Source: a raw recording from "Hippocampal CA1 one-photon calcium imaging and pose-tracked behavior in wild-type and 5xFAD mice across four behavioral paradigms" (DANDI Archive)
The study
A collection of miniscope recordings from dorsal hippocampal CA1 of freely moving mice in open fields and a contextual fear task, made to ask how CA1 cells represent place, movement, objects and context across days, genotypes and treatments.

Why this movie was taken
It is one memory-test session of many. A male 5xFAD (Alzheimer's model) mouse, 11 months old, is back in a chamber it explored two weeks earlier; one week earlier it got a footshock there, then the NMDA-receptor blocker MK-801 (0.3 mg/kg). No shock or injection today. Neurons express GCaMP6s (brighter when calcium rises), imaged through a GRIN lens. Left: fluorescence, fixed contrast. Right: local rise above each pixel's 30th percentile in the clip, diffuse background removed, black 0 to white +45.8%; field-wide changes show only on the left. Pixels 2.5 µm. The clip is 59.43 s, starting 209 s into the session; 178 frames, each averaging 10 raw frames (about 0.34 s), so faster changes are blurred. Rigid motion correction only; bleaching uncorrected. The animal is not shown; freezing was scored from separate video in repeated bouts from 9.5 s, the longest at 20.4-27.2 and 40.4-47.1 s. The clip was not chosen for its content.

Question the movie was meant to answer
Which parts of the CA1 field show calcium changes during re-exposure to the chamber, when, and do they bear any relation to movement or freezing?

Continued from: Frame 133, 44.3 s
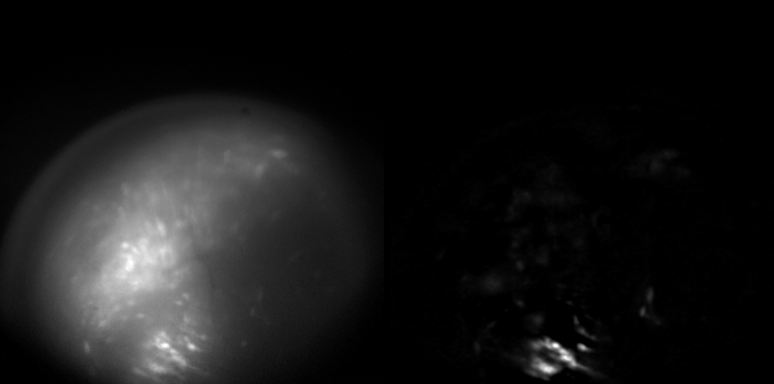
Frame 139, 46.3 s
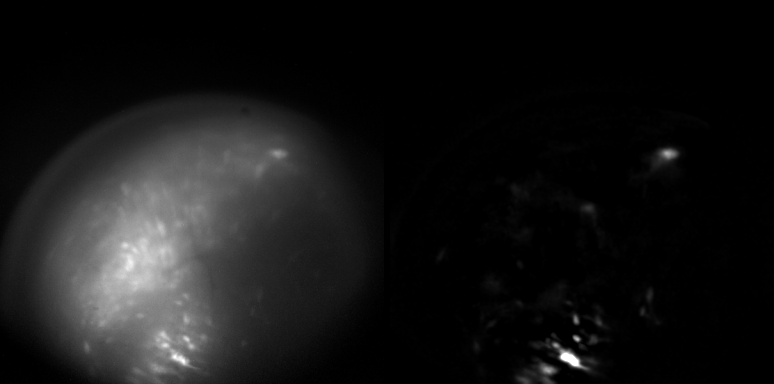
The renewed burst narrows onto one dominant cluster cell, then other CA1 cells fire, including distant ones. At 44.7 s a soma at the base of the tapering process brightens sharply and peaks at 45.0-45.3 s. By 46.3 s its raw fluorescence has fallen only about 7%, while the process has dropped to roughly 40% of its own peak. This supports the process being its dendrite, clearing sooner than the soma, and suggests that a strong burst is ending rather than continuing unchanged. Its ring-group partners dim as their calcium clears.

Nearby, a compact cell switches on at 45.0 s. The tapered far-side cell fades by then, and a separate small cell farther up brightens by 46.3 s as small neighbours toward the dim half strengthen. Across the field, the opposite-edge cell turns on at 45.3 s with a soft tail, probably a process, that fades before the soma. At 45.7 s a bright-tissue chain cell follows, at the site that fired at 9.7 and 13.8 s, so it rejoins after half a minute of little activity.

The rim shows faintly at 45.3-45.7 s, so slight shift may colour the weaker signals. Recruitment is staggered over a second within the long freezing bout, so immobility here accompanies changing activity in distant cells, with no common onset.

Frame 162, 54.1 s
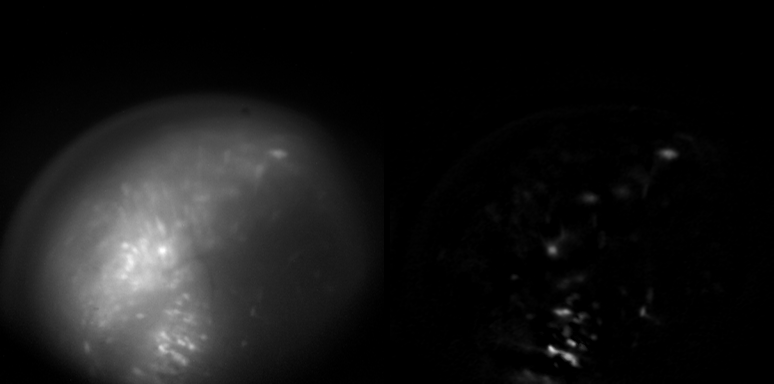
CA1 firing spreads from one dominant cell to a wider, changing set of neighbours after the long freezing bout ends at 47.1 s. The dominant cluster cell still looks intense at 49.0 s, but its raw fluorescence falls steadily throughout, to about 60% of its peak rise by 48.7 s, as expected if its bursting has stopped or slowed and calcium clears. Its neighbour with a tapering process, active many times before, fires again at 47.7 s. By 49.0 s two cells nearer the bright tissue have switched on; one peaks near 51.4 s and fades while the other dims and recovers at 53.4 s, so they do not share one time course.

The opposite-edge cell fires a second burst at 48.4 s, which prolongs its signal before it declines. A blurred bright-tissue source flares with faint arms at 51.4 s, and a compact cell with short processes, probably dendrites, lights up at 54.1 s.

A faint arc at 47.7 s suggests focus shift, and the tissue moves nearly 2 µm around 49.4-51.0 s, mostly in the gap between freezing bouts (48.7-50.5 s), probably from renewed movement. The staggered local rises still favour firing, but similar turnover during freezing argues against a simple movement signal.

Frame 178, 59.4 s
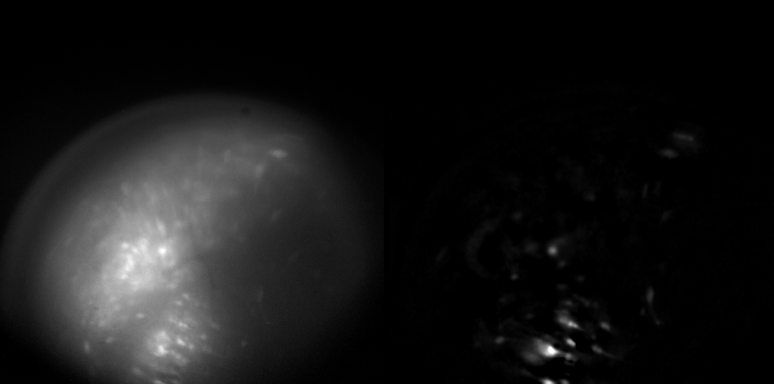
The CA1 cluster ends the clip in another local burst of firing, as its cells take over from one another. One cell jumps at 56.4 s and then dims slowly, while an upper neighbour decays. At 57.8 s a cell cut by the field's edge rises, roughly 60 µm from the edge site that dominated earlier, so it is probably a different neuron. By 58.4 s one soma of the adjoining pair turns intense, with streaks fanning toward the bright tissue, probably its dendrites. By 59.4 s a broad glow surrounds that soma, suggesting deeper neighbours or neuropil, and a tapered cell farther up has joined.

In the bright tissue, the compact cell peaks near 54.4 s and declines slowly after its short processes fade, again as if dendrites clear first. The opposite-edge cell wanes as a fainter neighbour appears.

The returning arc and rim suggest focus shift, but the cluster's rise is too strong and local for that. It begins just before a freezing bout scored from 58.2 s and grows within it. The same patch surged during both long bouts, but also at 2-3 s while the animal was moving, so this clip shows recurrent local recruitment without a consistent tie to freezing.

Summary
Dorsal CA1 pyramidal neurons combine CA3 and entorhinal input under local inhibition. When they burst, calcium enters and GCaMP6s brightens, then fades over a second or more, so each bright cell reports recent firing. Throughout this minute, small, changing sets of cells fired, mostly in one cluster near the edge of the field, with a chain of blurred, probably deeper cells in the bright tissue and a few opposite-edge cells joining intermittently. Several cells returned; one with a tapering extension fired at 1.7, 6.4, 9.7-10.1, 33.6, 36.3, 39.6, 42.0 and 47.7 s. Several distant cells rose together near 7.4 s, no more than chance allows. From 21.2 s one cluster cell filled its processes with calcium and neighbours joined stepwise, peaking near 23.8 s; the group wound down by 29.9 s. The cluster surged again at 36.3-37.3, 43.0-45.3 and 57.8-59.4 s. The dim half stayed nearly silent, perhaps because expression or focus was poor there. Separately, diffuse glow across the whole field fell about 14% from 9.4 to 15.4 s as the animal stopped moving.

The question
The movie answers this partly. Where and when are fairly clear: the edge cluster changes most and throughout (0.0, 23.8, 36.9, 59.4 s), while the bright-tissue chain and opposite-edge cell are active intermittently (7.7, 10.1, 45.3 s) and nearly quiet at 39.6 s. Resolved cells show no clear relation to freezing: onsets came at about 2.1 per second in freezing and 2.0 otherwise. The cluster surged inside bouts (21.2-23.8, 43.0-45.3 s) but also at 2.0-3.0 s during movement, and it dimmed across the onset at 40.4 s. After 9.5 s it was modestly brighter during freezing, a difference that disappears over the whole clip. The diffuse glow does relate to behaviour: it was highest in the first 10 s, when body motion was strongest, fell at 10 of 13 freezing onsets and rose at 9 of 12 ends. Whether that is neuropil activity, blood volume or focus is unknown. One mouse and one minute cannot exclude a weak cellular relation or reveal memory, genotype or drug effects.

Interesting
1. Neighbouring cluster cells were recruited stepwise over about a second (21.2-22.2 s), and the same patch surged later. Shared input or weak local inhibition could do this; CA1 inhibition is reduced in young 5xFAD slices (PMC8204558). I am fairly sure of the sequence, but unsure of its cause, since scattered light may mix cells. Two-photon imaging in 5xFAD and wild-type mice, with interneurons silenced or activated, would test it.

2. Fine processes brightened with some strong bursts and faded before their somata. One second after its peak at 30.9 s a process held about 55% of its peak and its soma 88%; at 46.3 s another pair held 40% and 93%. Each is scaled to its own peak, so visibility alone does not explain it, and simple blurring of the soma would not either. Dendrites may clear calcium faster, or later spikes may invade them less. I am fairly sure of the order. Fast two-photon imaging of soma and dendrite would separate the causes.

3. The diffuse glow rose and fell with movement (up at 16.1, 19.5 and 39.3-40.6 s, down after 9.4, 20.5 and 40.6 s), even where no cells resolve. It also tracked running speed in an open-field recording of this mouse, but the link was weaker in two other mice. I am moderately sure it is real and unsure of its origin. Imaging a calcium-insensitive fluorophore alongside GCaMP would separate neuropil calcium from blood volume and focus.

